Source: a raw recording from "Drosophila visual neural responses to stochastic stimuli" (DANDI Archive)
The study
The authors altered ion channel expression in single neuron types of the fruit fly motion-detection circuit and asked how the timing of excitatory and inhibitory inputs relates to the speed tuning of the direction-selective T4 and T5 cells. Mi1 is an excitatory medulla input to T4.

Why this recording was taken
It is one of many, collected to measure visual responses of single cell types in control and manipulated flies. Here a living female expresses RNAi against the sodium channel para in Mi1. Two-photon imaging (930 nm) of the optic lobe shows GCaMP6f in Mi1, brighter as calcium rises. There is one greyscale fluorescence panel. The clip is an excerpt (raw frames 8689-9468 of 11577), 195 frames covering 0 to 59.69 s on the clip's own clock. Four raw frames are averaged per frame, about 0.31 s, so faster changes are blurred; times assume 13 Hz (a header says 3 Hz, taken to be an error). Visual stimuli were used in the session, but what was shown during the clip is not stored. Stripes or uniform flicker are probably stray stimulus light. Frames appear already motion-corrected, which can leave black margins and jumps. Light smoothing, fixed contrast, no bleaching correction; scale not recorded; orientation may be rotated or mirrored. The clip was not chosen for its content and may be uneventful.

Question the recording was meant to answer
How does calcium in Mi1 neurons vary over time during visual stimulation when para is targeted by RNAi?

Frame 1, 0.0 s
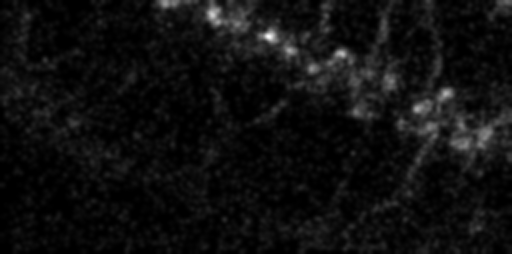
The system is a sheet of Mi1 neurons in the optic lobe of a living fly. Other work shows one Mi1 per medulla column, each with a cell body above the neuropil and a thin neurite that spreads arbors in layers M1, M5 and M9-10. Light increments hyperpolarise L1, which reduces its inhibitory glutamate release; Mi1 then depolarises, calcium enters, and acetylcholine released in M10 excites T4 dendrites. Mi1 signals largely by graded voltage, but para, the fly's voltage-gated sodium channel, could amplify or sharpen that signal. The RNAi tests this by lowering para in Mi1 alone, and GCaMP6f reports the calcium that follows. How complete the knockdown is cannot be judged here.

At this moment the Mi1 arbors form one oblique layer of bright clusters, probably branches and synaptic swellings of neighbouring columns, while the thin neurites joining layers are dimmer. Because neurites leave the layer on both sides, it is perhaps M5 or M1 rather than the terminal layer, though the plane could mislead. The clusters differ in brightness, but one frame cannot separate calcium from indicator level, arbor volume or focus, so this is only a baseline and not yet evidence of a visual response.

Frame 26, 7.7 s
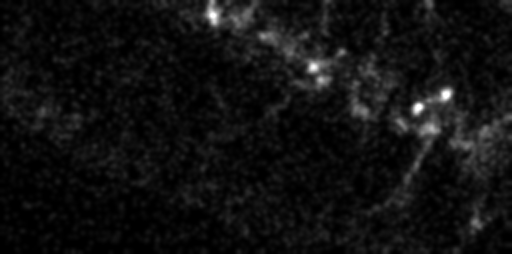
Calcium in the Mi1 arbors probably fell together, then rose together, before one part of the sheet drifted apart. The layer dims from about 1.2 s, stays low until 3.4 s, and nearly doubles by 4.0 s, taking in the near-end swelling, its neighbours, the far-end pair and a neurite above the layer. A shared fall and rise would fit a common loss and return of excitatory drive. The sheet then stays raised with frame-to-frame flicker that most arbors share. GCaMP6f is fast enough to follow changes over seconds.

One mid-sheet swelling behaves differently, climbing mainly from 4.9 s to become among the brightest at 5.2-6.5 s. Its small companion and the process below them emerge with it, while a swelling just above and one neurite above the layer fade, so tissue moving through the focal plane probably explains much of this late rise. Mi1 can still modulate calcium under para RNAi, as graded signalling would allow, but without stimulus timing or a control the knockdown's effect cannot be judged.

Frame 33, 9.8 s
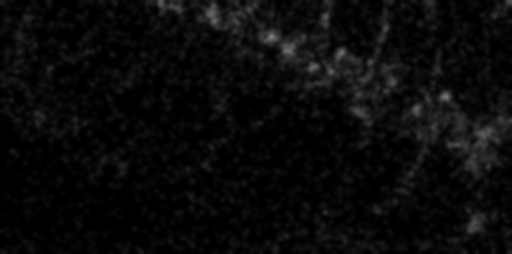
Calcium probably fell across much of the Mi1 sheet between 8.9 and 9.8 s, ending the raised spell of the earlier seconds. Most arbors dip at 8.0 s and partly return at 8.3 s. The near-end swelling then declines steadily, while the far-end pair holds until about 8.9 s and loses roughly half its signal in a single step by 9.2 s. A thin bridge joins this pair, so the two swellings may belong to one Mi1 arbor sharing the same voltage rather than to two columns. Falls completed within about a second are compatible with GCaMP6f decay once excitatory drive wanes, without needing unusually slow calcium clearance.

The fall is not uniform: the diffuse arbors at the far end of the layer lose less. The mid-sheet swelling has dimmed earlier than the pair. Focus probably contributes, because one neurite above the layer becomes clearer by 9.8 s while the process below weakens, as tilting or drifting tissue would produce. Nothing here isolates an effect of para RNAi.

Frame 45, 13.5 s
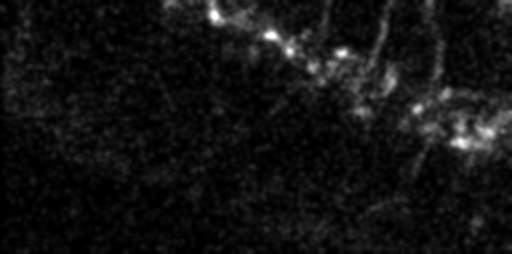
Calcium in the Mi1 sheet probably sank to a shared low and then rose in nearly every column together, as it had at the previous recovery. The arbors keep dimming until about 11.4-11.7 s, now including the diffuse far-end arbors that had held up before. Brightening begins by about 12.0 s and is strong along most of the layer by 12.9-13.5 s. Such synchrony would fit a widespread light increment or release from darkness, relieving L1's glutamatergic inhibition of many Mi1 cells at once; a state-dependent input is also possible.

Focus may exaggerate the rise: the neurites above the layer brighten too, swellings look sharper, and the far-end arbor resolves into new bright spots. The mid-sheet swelling lags until 13.5 s although the swelling just above it is bright by 12.9 s, which suggests the plane first cuts the upper part of this region. The isolated spot below the layer stays weak, so a simple increase in overall illumination is unlikely, but tilting tissue could spare it. If calcium dominates, para knockdown has not abolished coordinated Mi1 activation, though its size and speed cannot be judged without a control.

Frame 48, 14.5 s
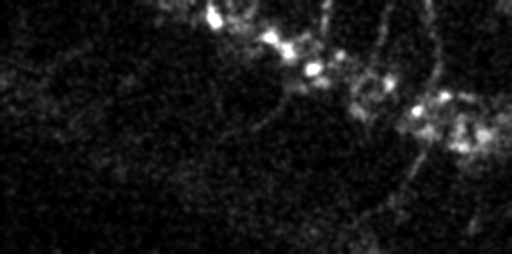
Calcium probably kept rising across most of the Mi1 sheet. The layer brightens further from 13.5 to 14.5 s, with the near-end swellings, their neighbours and the far-end pair all gaining, the pair most at 14.2-14.5 s. The mid-sheet swelling climbs furthest, from weak at 13.5 s to among the brightest at 14.5 s, with little gain around 14.2 s. Only the outermost far-end arbors, bright at 13.5 s, dip at 13.8-14.2 s before recovering. Continued common excitatory drive could produce the shared rise, and columns viewing different points could add the small differences.

The imaged plane is clearly shifting as well. One neurite above the layer emerges while its neighbour fades, a mid-sheet arbor opens into a ring, and thin processes below become traceable farther from the layer. The mid-sheet swelling's steep climb coincides with its process appearing, so focus probably adds to it. Neurites on both sides strengthen the reading that this is not the terminal layer. Para's contribution stays unresolved.

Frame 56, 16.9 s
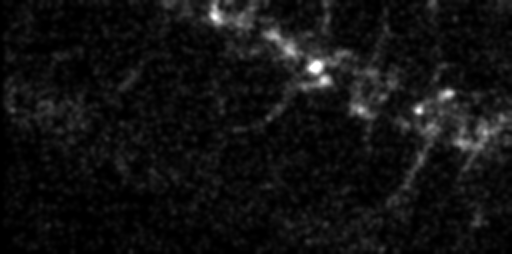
Calcium probably stayed high, and may have risen, in the mid-sheet Mi1 swelling while it declined toward the near end, so the divergence between neighbours continues. The two adjoining swellings recover from a brief shared dip and are still strong at 15.7 s, then fade steadily to 16.9 s. The mid-sheet swelling instead peaks around 16.0-16.6 s together with a smaller spot beside it, which may be part of the same arbor sharing its voltage. If this is calcium, excitatory drive outlasts that in the neighbours by about a second, as columns viewing different points might show.

Tissue drift competes again: the neurites above weaken, while the process below the mid-sheet swelling stays traceable and another emerges beneath the far-end arbors. The ring-like arbor loses its outer swelling as its inner edge sharpens and sends out a short process, which looks like a changing optical section rather than growth within seconds. Sustained signal therefore cannot yet be attributed to para-depleted Mi1 physiology.

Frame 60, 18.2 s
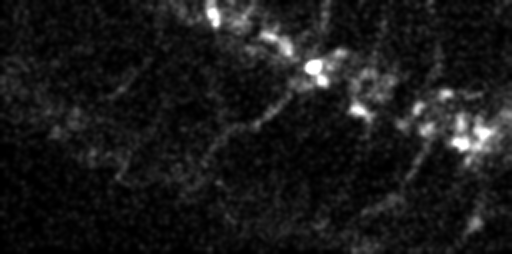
Calcium probably rose again across much of the Mi1 sheet, in two quick steps. After a brief shared dip at 17.2 s, the far-end arbors, the near-end swelling, and the mid-sheet swelling and its companion all strengthen by 17.5 s. At 17.8 s most of them slip back while the outermost far-end arbors hold, and by 18.2 s nearly the whole layer is far brighter. The far-end pair dims at 17.8 s and only partly returns, so the rise is uneven. Repeated joint brightening could reflect brief broad light increments with local differences, although the stimulus is unknown.

The mid-sheet process can now be followed to a faint, diffuse band roughly parallel to the bright layer. The band looks continuous and bows away from the bright layer, whereas the bright layer breaks into ring-like arbors. In control recordings of this study, the continuous layer lies beside labelled cell bodies and the ring-like layer lies deeper. By that match the band is probably M1, the bright layer M5, and the neurites on the opposite side the axons bound for M9-10. The process's longer visible course suggests a shifting plane, so focus may inflate the rise. Para's contribution remains unresolved.

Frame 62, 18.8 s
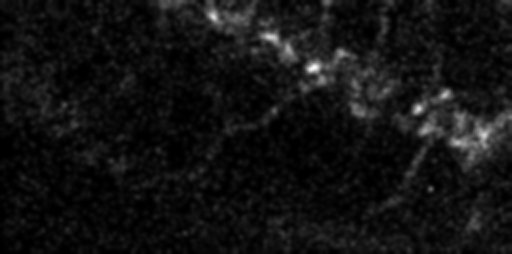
Calcium probably fell across most of the Mi1 sheet, so the joint brightening at 18.2 s was a brief peak rather than the start of a plateau. The decline is already widespread by 18.5 s and deepens by 18.8 s: the mid-sheet swelling shrinks and its companion fades, the bright base of the ring-like arbor is largely lost, and the near-end and far-end arbors weaken. A drop within about 0.6 s is compatible with GCaMP6f decay once excitatory drive ends. A widespread light decrement could do this, by depolarising L1 and restoring its glutamatergic inhibition of Mi1, but the stimulus is unknown.

Two small far-end spots hold up, one recovering after a dip at 18.5 s, and a neurite above the layer appears as the others dim. The processes running toward the faint, probable M1 band also change in clarity. Tissue drift therefore probably contributes, and this fast fall cannot be read as an effect of para knockdown.

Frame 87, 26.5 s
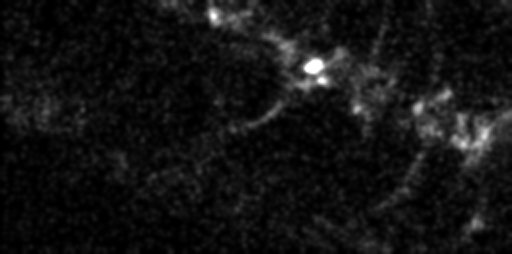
Calcium probably rose and fell across the Mi1 sheet while the mid-sheet arbor passed out of the focal plane and back. The layer rebounds at 19.1 s and drops again by 19.7 s. It then climbs from 21.2 s to a short peak at 22.5 s, shared by the near-end swelling, the far-end pair and the outermost far-end arbors, which fits common excitatory drive. The mid-sheet swelling hardly joins in. By 20.0 s it is nearly lost together with its process, while the swelling just above it and the neurites above the layer stay clear through 22.8 s. Those opposite changes fit tissue shift better than a local calcium fall.

Swelling and process re-emerge together by 24.3 s as the upper swelling fades. By 25.2 s the mid-sheet swelling, the far-end pair and the near-end swelling are all very bright. The pair and the near-end swelling then weaken by 26.5 s, whereas the mid-sheet swelling holds and its small companion strengthens, suggesting one arbor with a shared voltage. Local excitatory drive could explain this, although further drift could too. Para's contribution remains untested.

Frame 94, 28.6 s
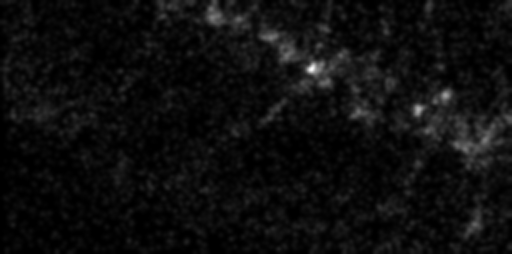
Calcium probably rose across most of the Mi1 sheet, held for under a second, then fell nearly everywhere. The mid-sheet companion, near-end swelling and far-end arbors strengthen by 26.8-27.1 s and remain largely bright at 27.7 s. All are weaker by 28.0 s and fall further by 28.3 s, while the arbors and the processes running toward the faint band largely keep their shapes. The layer as a whole loses about half its signal between 27.4 and 28.6 s. That shared fade, reaching neurites as well as swellings, fits waning excitatory drive spreading through each graded neuron better than sideways drift does. A widespread light decrement could cause it, but the stimulus is unknown. The mid-sheet swelling seems to outlast its companion, though it is bright enough to saturate the display, which may hide its early decline.

By 28.6 s the mid-sheet swelling and the band-side processes are much fainter, yet the far-end pair changes little, so focus may contribute late. Coordinated modulation persists under para RNAi, but its dependence on para cannot be judged without a control.

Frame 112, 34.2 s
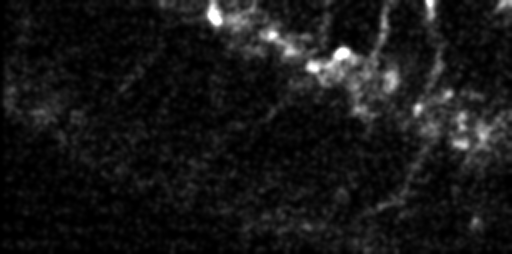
Calcium in the Mi1 sheet probably stayed low for several seconds, then rose together along nearly the whole layer, more than doubling between 33.2 and 34.2 s. Focus shifted first: by 29.5 s the mid-sheet swelling, its small companion and their process are nearly lost, while a different swelling on the side away from the faint band emerges with the neurites on that side. This second swelling, the ring-like arbor's side nearest it and one neurite strengthen around 31-32 s while the rest of the layer stays dim, from local drive or a favourable plane.

By 34.2 s the near-end, mid-sheet and far-end arbors are much brighter, as are the neurites away from the band and the far-end process, now traceable to the faint band. Brightening on both sides of the layer, in structures already visible, fits graded depolarisation spreading through each Mi1 cell better than drift alone. A widespread light increment could drive it, though the stimulus is unknown. The mid-sheet swelling returns joined to the second swelling by a short bridge, so focus adds something and the two may be parts of one arbor at different depths. Strong coordinated rises occur under para RNAi, but without a control their normal size is unknown.

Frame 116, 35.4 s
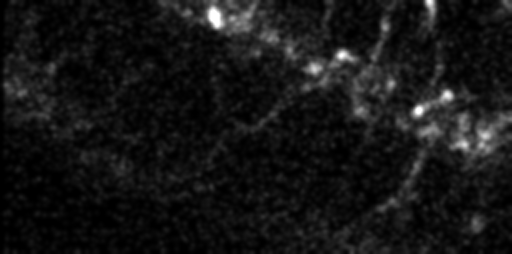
Calcium probably waned in the middle of the Mi1 sheet after the shared rise, while other arbors held or strengthened, so the columns diverge again. The mid-sheet swelling and the second swelling bridged to it stay strong at 34.5 s, then dim through 35.1 s, and the adjoining swellings toward the near end fade most by 35.4 s. The near-end swelling remains bright, and the far-end pair brightens from 35.1 s, its bridge now distinct. Local visual drive or different response decay could produce this, but the stimulus is unknown.

Focus is a strong competitor. The mid-sheet process becomes clearer at 35.4 s as the swellings it leaves weaken, whereas falling depolarisation shared through one graded neuron should tend to dim both. This process can now be followed from beneath the mid-sheet arbor, through a kink, toward the faint band, and so probably links an M5 arbor to M1. The fade therefore says little about para.

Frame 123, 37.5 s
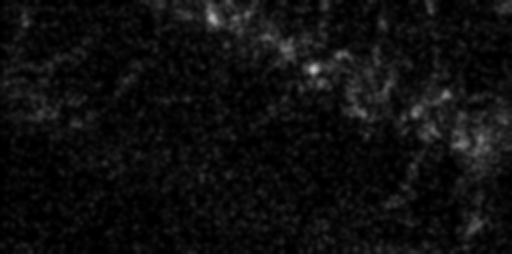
Calcium probably fell across the Mi1 sheet and along its neurites, after a brief partial recovery. Most arbors dim by 36.0 s. The mid-sheet swelling, its small companion, their near-end neighbours and their process then strengthen together at 36.3 s, before a steep, nearly sheet-wide drop by 36.9 s that leaves the layer at about half its 36.3 s signal by 37.5 s. The near-end swelling, far-end pair, neurites away from the band, far-end process and faint band all weaken while the arbors largely keep their places. Loss from the probable M1 band, through M5, to the axons bound for M9-10 fits waning depolarisation through whole graded neurons, perhaps after a widespread light decrement, though the stimulus is unknown and axial movement could also dim everything.

The second swelling, bridged to the mid-sheet one, fades from 35.7 s and does not share the 36.3 s recovery. Since the companion does share it, the second swelling probably lies at another depth, or in another cell. The spot beyond the far-end arbors briefly elongates into a process, so it is probably a neurite cut obliquely. Para's role stays unresolved.

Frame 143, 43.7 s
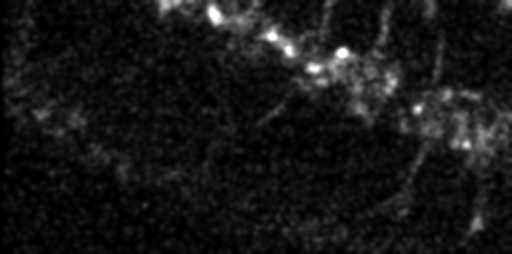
Calcium in the Mi1 sheet probably stayed low for about four seconds, with small, incomplete recoveries, then roughly tripled along nearly the whole layer between 43.1 and 43.7 s. The arbors strengthen modestly at 38.2 s, are faint by 39.1 s, partly recover around 40.5 and 42.3 s, and are faint again at 42.8-43.1 s. Near-end, mid-sheet and far-end arbors then all brighten strongly, as do the neurites away from the faint band, the processes toward it and part of the band itself. Engagement of whole neurons within about 0.6 s again fits graded depolarisation, perhaps after a widespread light increment, though the stimulus is unknown.

The mid-sheet swelling is nearly lost from 39.1 to 43.1 s while the second swelling bridged to it persists, and both shine at 43.7 s. The mid-sheet process sharpens at the same time, so a returning focal plane probably adds to the rise there. Repeated strong activation shows Mi1 calcium remains responsive under para RNAi, but not whether its gain or timing is normal.

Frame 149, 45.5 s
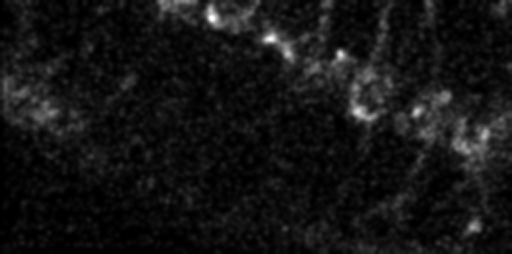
Calcium in the Mi1 sheet probably stayed raised, declining only slowly after the shared rise, while a shifting optical section made neighbours diverge. The layer keeps most of its signal until about 45.2 s. The mid-sheet swelling weakens from 44.3 s and is nearly lost by 45.5 s, its process having largely faded already. The second swelling bridged to it peaks by 44.0 s, thins into a bent branch by 44.9 s and only partly returns. The near-end swelling holds until about 44.9 s, then weakens.

Over the same period the ring-like arbor's base strengthens and briefly shows a short process, and by 45.5 s the arbor stands out as a ring. The near-end arbor opens into a similar curve. Mi1 branches probably encircle the core of their column here, so the plane now cuts them more squarely; growth would be far slower. The far-end pair brightens until about 45 s, then dims, and the near-end part of the faint band gathers into a denser patch that stays bright as the mid-sheet fades, perhaps M1 arbors coming into focus. None of this isolates para's role.

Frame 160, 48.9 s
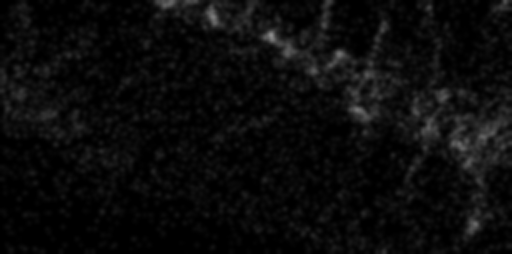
Calcium probably stayed raised in most Mi1 arbors until about 47.7 s, then fell across the sheet, most steeply between 48.6 and 48.9 s. The mid-sheet swelling reappears by 46.2 s and strengthens to 47.4 s, its process clearest at 47.4-47.7 s, while the ring-like arbor keeps its shape through 46.8 s. The swelling's return without a matching sheet-wide rise supports focus, rather than calcium loss, as the cause of its absence.

By 48.3 s the mid-sheet swelling, far-end pair and near-end patch of the faint band have all weakened, and by 48.9 s the layer is faint with its outline roughly intact. Loss from M5-like arbors and the probable M1 band over the same second fits waning drive through graded neurons, perhaps a light decrement, though the stimulus is unknown. Two neurites away from the band stay traceable, and the spot beyond the far-end arbors is strong at 48.3 s before dimming, so focus still contributes. A thin process links this spot to those arbors by 47.4 s, supporting an obliquely cut neurite. Para's role remains unresolved.

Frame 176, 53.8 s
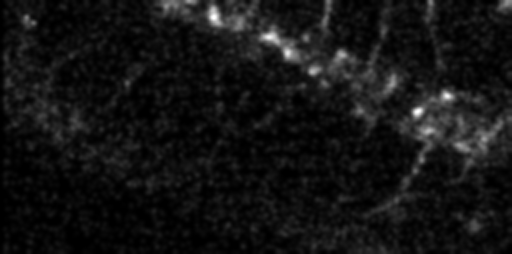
Calcium in the Mi1 sheet probably reached a low near 50.5 s, rose briefly along most of the layer at 51.4 s, fell by 52.0-52.6 s, and rose again more strongly by 53.8 s. In the second rise the near-end swellings, the far-end pair, the neurites away from the faint band and the process leaving the pair's arbor brighten together, with a clear gain in the band. That reach fits graded depolarisation through whole Mi1 cells. Two rises within about 3 s suggest fluctuating excitatory drive, perhaps repeated light increments, but the stimulus is unknown.

The second swelling beside the mid-sheet one is prominent in the first rise, climbs again to 53.5 s, then weakens at 53.8 s just as the mid-sheet swelling and the rest of the layer strengthen. This is the same opposite pairing seen before, so depth explains it better than a column with its own visual drive. The spot beyond the far-end arbors remains weak despite the rise, while the far-end process sharpens, looks beaded and bends toward the band, probably M1. Mi1 can rise again within seconds under para RNAi, but only a control could show whether that timing is altered.

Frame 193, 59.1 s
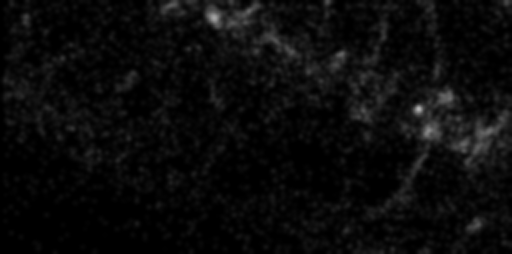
Calcium probably kept climbing in one far-end Mi1 column until 55.1-55.7 s, stayed raised there, and then fell across the sheet between 58.5 and 59.1 s. The far-end pair, the arbor base beneath it and the process leaving that base all strengthen by 55.1-55.4 s and remain visible together. The bridge between the pair also persists, supporting one neuron whose parts share a graded voltage. Much of the layer between the near end and this arbor dims at 54.5 s, partly recovers by 55.1 s, then fades from about 56.6 s, while the near-end swelling stays bright, so excitatory drive probably differs between columns.

The final drop halves the sheet's signal and takes in the pair, its process, the near-end swelling, the mid-sheet swelling and the faint band, as a widespread loss of drive would, perhaps a light decrement, though the stimulus is unknown. The spot beyond the far-end arbors strengthens up to 58.5 s and then falls with the rest. Two neurites away from the band stay traceable, so focus may still contribute. Mi1 can sustain calcium for seconds under para RNAi, but whether that duration is normal needs a control.

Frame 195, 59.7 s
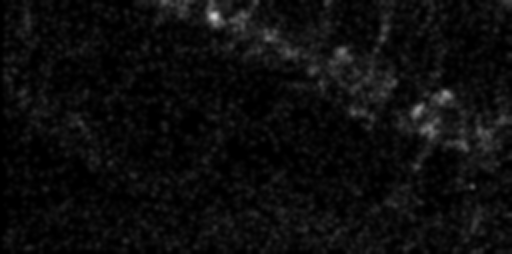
The Mi1 sheet probably stayed at low calcium, with no new coordinated rise before the clip ends. The near-end swelling and far-end pair persist with only flicker-sized changes, while the outermost far-end arbors weaken by 59.4 s. The process leaving the far-end arbor stays faint, and by 59.7 s only the part nearest the arbor can be traced. This last fading is too small to separate residual calcium clearing from a shifting plane.

Some focus change is likely: one neurite away from the faint band grows clearer at 59.7 s while its far-end neighbour is nearly lost, and the spot beyond the far-end arbors fades toward a faint process, again suggesting an obliquely cut neurite. Across the clip, Mi1 calcium probably rose and fell repeatedly under para RNAi, with raised spells of several seconds recurring about every 10 s. Such regularity could come from the stimulus, but without its timing or a control, para's contribution cannot be determined.

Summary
Light increments hyperpolarise L1, which releases less inhibitory glutamate onto Mi1. Mi1 then depolarises, admits calcium and excites T4. Here Mi1 arbors form one layer, probably M5. Thin processes run from it to a faint, outward-bowed band, probably M1, and neurites on the other side are probably the axons bound for M9-10. This orientation rests on control recordings of the same study, in which the comparable continuous layer lies beside labelled cell bodies and ring-like arbors lie deeper.

Calcium in this sheet probably rose and fell repeatedly. Widespread rises came at about 3.4-4.0, 12.0-13.5, 17.2-18.2, 21.2-22.5, 26.8-27.4, 33.2-34.2, 43.1-43.7, 50.5-51.4 and 52.6-53.8 s, and broad falls near 1.2, 9, 18.5-19.7, 28, 36.9, 48.9 and 58.8 s. Many changes reached arbors and the neurites on both sides together, as graded depolarisation of whole cells would.

The focal plane also shifted. It hid the mid-sheet swelling, its small companion and their process together, notably at 20-24, 29-33 and 39-43 s, while a second swelling bridged to them stayed clear. Part of every fluctuation may therefore be tissue movement.

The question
The movie answers this partly. With para targeted, Mi1 calcium probably still varies over seconds, mostly through near-synchronous rises and falls. The best evidence is the rises at 33.2-34.2 s (about twofold) and 43.1-43.7 s (about threefold) and the falls at 36.3-37.5 and 58.5-59.1 s (each to about half), which involve structures on both sides of the layer. Divergence in the mid-sheet, as at 14.5-16.9 and 45.5 s, is weaker evidence, because focus changed.

Slow fluctuations also occur in two control recordings, so their presence is not peculiar to the knockdown. Whether they follow visual stimulation, or differ from normal in size or timing, cannot be judged: stimulus timing, matched controls and a measure of knockdown are missing. Averaging to 0.31 s also hides fast kinetics, where sodium channels might matter most.

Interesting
1. Some arbors open into rings, clearest at 45.5 s and partly visible at 16.9 s, and control flies show similar rings. Mi1 branches may encircle other processes at the column core; in the larval medulla, Mi1 occupies a grid-like region around R8 and R7 (PMC12346307). I am moderately confident in the geometry, but not in what fills the adult centre. A volume stack with a second label for L1 or other column neurons would test this.

2. Raised spells recur about every 10 s (best fit 9.85 s, about half of the sheet's variance), roughly five seconds high and five low. Five other clips from different flies, two of them controls, also have their strongest component near 10 s, though clearly only in some. If the assumed frame rate holds, a shared stimulus cycle seems likelier than a state rhythm of one fly, but periodic movement is not excluded. Confidence is moderate. Stimulus logs, a recording in darkness and a calcium-insensitive red marker would separate these.

3. The mid-sheet swelling and its small companion change together, while the second swelling bridged to them often does the opposite, as at 36.3 s. The pairing with neurites on the same side suggests different depths, so this is probably focus rather than independent calcium within one arbor. Whether they belong to one cell is unknown. Sparse labelling with fast volumetric calcium and voltage imaging would test it.

